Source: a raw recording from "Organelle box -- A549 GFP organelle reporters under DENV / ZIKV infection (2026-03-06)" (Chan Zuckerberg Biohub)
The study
Live human lung adenocarcinoma A549 cells, each well carrying one GFP-tagged organelle marker, were imaged in 3D every 6 h on a spinning-disk confocal in four wells per marker: two uninfected, one given Dengue virus, one given Zika virus.

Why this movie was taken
It is one field of many in a collection made to record organelles and cell morphology with and without infection; it was not chosen for what it shows. This is the Zika well, D6 (8 fields with this marker; 9 Dengue, 17 uninfected). Left: GFP-tagged PEX3, a peroxisome marker, as a maximum projection that may not span the cells' whole depth, shown with gamma 0.7 and fixed contrast; the brightest parts can saturate. Right: the same field in label-free phase reconstructed from brightfield, one plane. Scale 0.353 µm per pixel. Four frames, at 0, 6, 12 and 18 h after the first; filming began a few hours after virus was added, exact delay and dose not given. No channel shows which cells are infected. Cells can move, divide or detach unseen between frames. Bleaching, drift and focus are uncorrected. Fields of one well may overlap and are not independent replicates.

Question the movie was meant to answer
Do the number, brightness or distribution of PEX3-GFP peroxisomes, or the shape, number and arrangement of the cells, change over 18 h in a Zika-exposed well, and does any change differ from uninfected wells?

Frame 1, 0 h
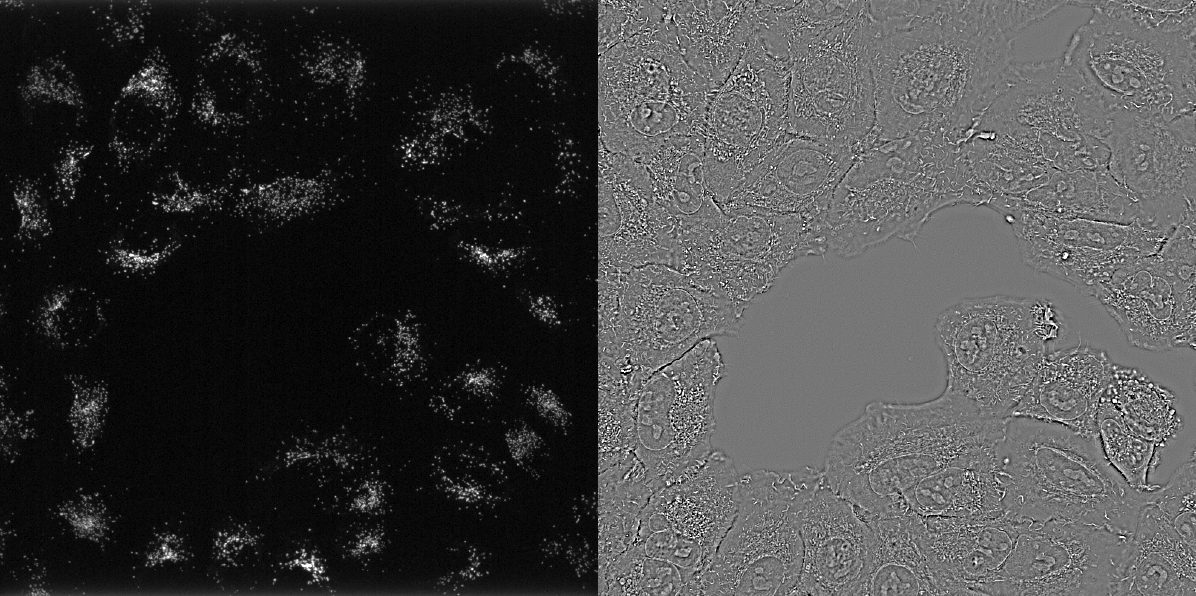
These A549 cells, derived from alveolar epithelium, carry PEX3-GFP in the membrane of their peroxisomes, which oxidise very-long-chain fatty acids, break down hydrogen peroxide and help make ether lipids. PEX3 docks PEX19, the chaperone that delivers new peroxisomal membrane proteins, and peroxisomes grow, divide and travel along microtubules. They also carry MAVS, an adaptor for antiviral RNA sensing. Zika replicates on remodelled ER. In other work it cut peroxisome number by 60-70% at 48 h in fetal astrocytes [PMC6678468]; its capsid binds PEX19, yet lowered peroxisome number in A549 cells even without that binding [PMC8874546]. So the experiment asks whether this population shrinks or rearranges.

At this first time point most cells look healthy: they lie flat in an epithelial sheet around a large cell-free gap of about 6,700 µm² and a second, small one, with intact nuclei, clear nucleoli and thin spread margins. Each has many separate peroxisomes, mostly small dots, densest on one side of the nucleus, probably near the microtubule-organising centre, and sparser toward the periphery. Some cells show them ringing a dark nucleus; a few brighter, elongated profiles could be tubules before fission or overlapping dots. Abundance and brightness already differ between cells. One compact, coarsely granular cell beside the gap looks stressed. A small blebbed body at a spread margin has no nucleus and is probably a ruffling or blebbing edge, which uninfected cells facing free space also show. Infection cannot be read here, so this is an early post-exposure reference, not a pre-virus baseline.

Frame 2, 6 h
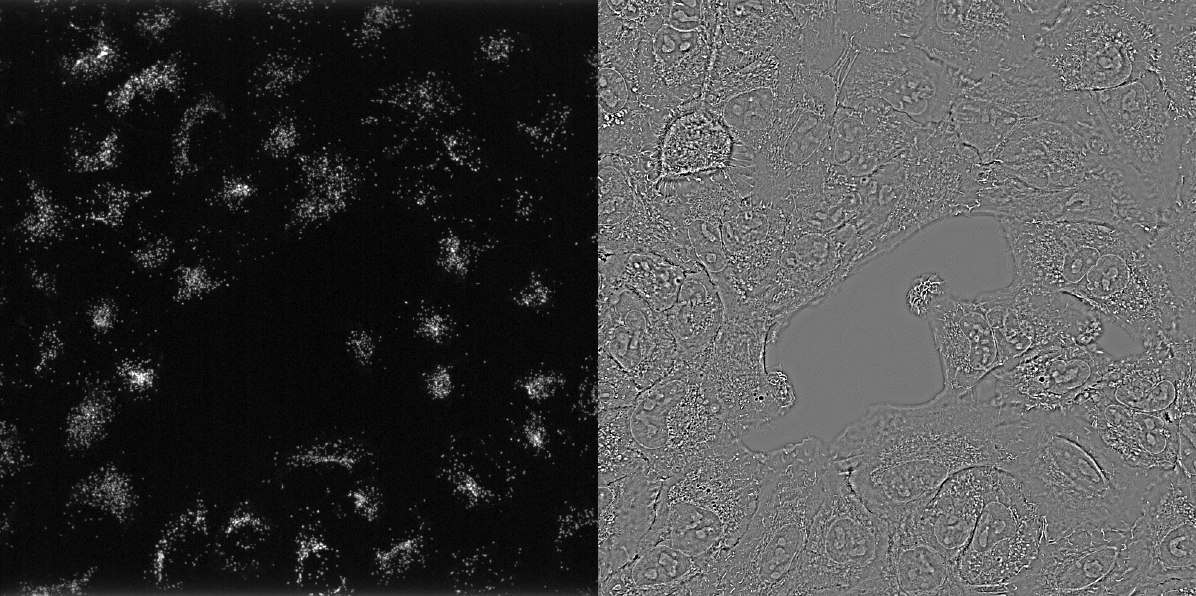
The epithelial sheet is closing its gaps: over 6 h the main one shrank from about 6,700 to 3,400 µm², and the small second one closed. Cells advanced from the upper and left sides and, about as much, closed the arm of the gap on the right, leaving a small separate pocket there. Lamellipodial crawling, probably with some help from division, would do this, and a long smooth margin on one side suggests a contractile actin edge. Uninfected sheets filmed alongside gain similar ground in the same interval, so there is no sign of widespread cytopathic damage so far.

Every well-labelled cell still carries many separate PEX3-positive peroxisomes of similar brightness, so there is no obvious field-wide loss. Several cells gather them into compact clusters or crescents cupping a dark nucleus, as crowded or repolarising cells would; this is not specific to Zika.

One cell has rounded up on fine retraction fibres, either entering mitosis or detaching under stress; its peroxisomes still form a crescent on one side. Small blebbed bodies at the gap edge lack a nucleus and show little PEX3 signal. They sit on spread margins, so they are probably protrusive ruffles or blebs of living cells, although cell fragments are possible. The compact cell seen earlier is no longer identifiable among flat neighbours, so calling it stressed is less secure.

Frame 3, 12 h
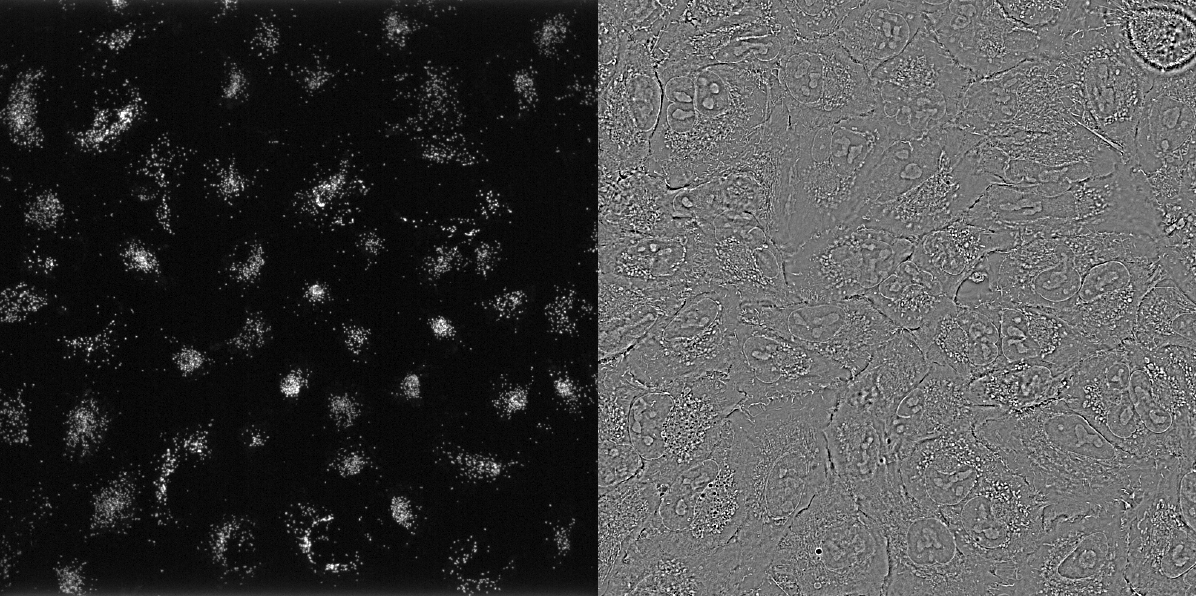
The epithelium has all but finished closing its gap: crawling cells filled the remaining half within 6 h, and nucleated cells now meet in a sheet there, leaving one pocket roughly 10-15 µm across. Sustained migration and junction-forming behaviour make widespread cell death unlikely so far, though single infected cells could still be present.

Peroxisomes remain abundant as separate PEX3-positive dots, with no field-wide dimming or depletion, but many cells now pack them into tighter clusters beside the nucleus: the typical cluster radius has fallen from about 5.9 to 4.6 µm. Several clusters fill a round juxtanuclear area that holds few of the coarse granules, which lie around it as a ring. Crowding over narrower, taller cells could contribute, and a projection brightens such cells, so this need not mean more PEX3 per cell. Uninfected sheets filmed alongside keep looser clusters mixed with the granules, even when nearly closed, so crowding alone is a weaker explanation. In other work Zika gathers ER into large perinuclear replication compartments [PMC10754076]; peroxisomes caught in such an area would look like this, but nothing here marks ER or virus. Other cells keep crescents or rings around the nucleus.

Where the earlier rounded cell lay there is now a flat cell with two or three nuclear lobes, possibly the same cell respread, but it cannot be traced. Another cell has rounded in the upper right corner, in mitosis or detaching. A few cells have coarser cytoplasmic granules, possibly swollen mitochondria, lipid droplets or vacuoles.

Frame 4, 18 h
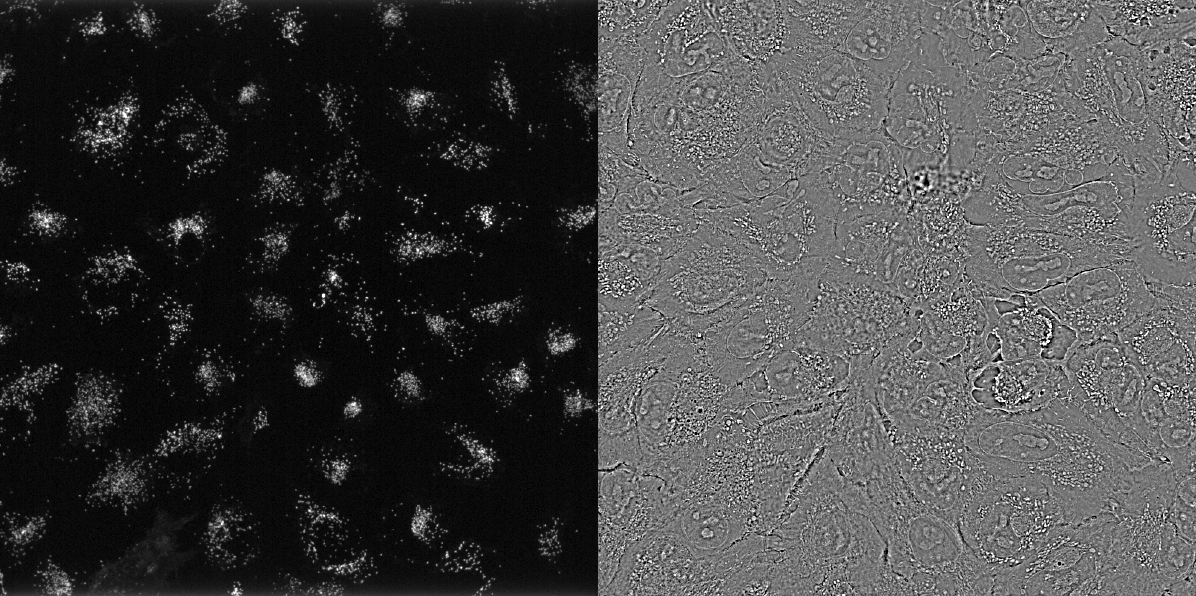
The closed epithelium stays continuous, and single cells change rather than the sheet collapsing. Two neighbouring cells right of centre have pulled in from the sheet, leaving clear spaces and thick, refractile edges. Two flat cells, each with its own interphase nucleus, already occupied this place 6 h earlier, so local retraction under stress is more likely than daughters respreading after division; large vacuoles are a less likely reading of the spaces. Both keep a cluster of peroxisomes. A refractile, vacuolated granular mass above the centre is probably a dying cell or its remains. The rounded cell in the upper right corner is gone, its fate unseen.

Most cells still hold abundant separate PEX3-positive dots, with no field-wide loss over 18 h. Many clusters remain compact and sit in a granule-poor area beside the nucleus, and several nuclei are notched or lobed around it. Uninfected fields at this time have looser clusters mixed with granules and mostly smooth nuclei, though a few of theirs are lobed too. A juxtanuclear viral ER compartment pushing on the nucleus could do this, but no channel marks ER or infection.

One spread, spiky-edged cell reaching in from the lower border newly shows faint, diffuse signal over its whole outline with only weak dots. Several cells in an uninfected well look the same from its first frame, so it is most likely a variant of the labelled line, perhaps with PEX3-GFP on other membranes, that crawled into view; it gives no evidence for viral peroxisome loss.

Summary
A549 epithelial cells spread and crawl over free substrate until neighbours meet. Their PEX3-bearing peroxisomes, which handle lipids and peroxide and also carry MAVS, are distributed along microtubules. At 0 h flat cells surrounded a large gap (about 6,700 µm²) and a small one, each cell holding many separate peroxisomes, usually denser on one side of the nucleus. By 6 h the sheet had filled half the main gap, and by 12 h all but a small pocket. More nucleated, labelled cells then occupied the field, through immigration and probably division. Peroxisomes stayed abundant while many cells packed them into compact clusters beside the nucleus, often in an area poor in granules; others kept crescents or rings. Single cells had rounded up at 6 and 12 h, with unseen fates. At 18 h the sheet was still continuous, but two neighbouring cells had pulled in, a vacuolated mass, probably a dying cell, had appeared, and several nuclei were notched or lobed. One spread cell at the border had faint, diffuse signal, as some uninfected cells do.

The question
The movie, read beside one other Zika field and four fields from two uninfected wells, answers the question partly. Cell arrangement clearly changed: the 0, 6 and 12 h frames show gap closure and crowding, and the 18 h frame a persistent sheet with a few retracted or probably dying cells. Gap closure is not Zika-specific, since uninfected sheets close at similar rates. Number and brightness show no loss: resolvable dots stayed near 42 per 1,000 µm² of cell (overlap in clusters hides some) and typical dot brightness rose by about 15%. Distribution did change: PEX3 signal at cluster centres was about 5 times that 5-8 µm away at 0 h, 9 times at 12 h and 7 times at 18 h. The other Zika field tightened likewise (4 to 10, then 8 times), while uninfected fields stayed near 4-6 times. Compact clustering therefore does differ from these uninfected fields, but both Zika fields come from one well, were more crowded, and contain unmarked infection. A Zika effect is suggested for arrangement, not shown, and not seen for number or brightness.

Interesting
1. Peroxisomes pack into a juxtanuclear area that excludes coarse granules at 12 and 18 h, and some nuclei bend around it. Zika is known to concentrate ER into perinuclear replication compartments [PMC10754076], which could gather peroxisomes and indent the nucleus; crowding or microtubule-organising-centre position could contribute. The clustering is fairly certain, the cause is not. Nuclear lobing is less certain: scored without knowing the well, 4 of 14 nuclei here and 10 of 19 in the other Zika field were lobed at 18 h, against 2 of 24 uninfected and 2 of 10 here at 0 h. Staining ER, double-stranded RNA, centrosome and PEX14 in matched-density wells would separate these.

2. One border cell at 18 h has diffuse PEX3-GFP signal. Several cells in an uninfected well show it from the first frame, so a variant in the labelled line is the likeliest source, with PEX3-GFP on other membranes, soluble GFP or autofluorescence all possible. That it is not specific to Zika is fairly certain. Staining for PEX14, catalase and plasma membrane, with an unlabelled control, would identify the signal.

3. Several cells have coarser, rounder cytoplasmic granules at 12 and 18 h. Phase contrast at the granule scale rose over 18 h in both Zika fields (about 15 and 26%) and fell by 2-16% in the uninfected ones. Swollen mitochondria, lipid droplets or vacuoles are possible. I am moderately sure of the change, since a single phase plane is focus-sensitive and wells differ. Mitochondrial dye, BODIPY and LAMP1 labelling with viral RNA detection would test it.

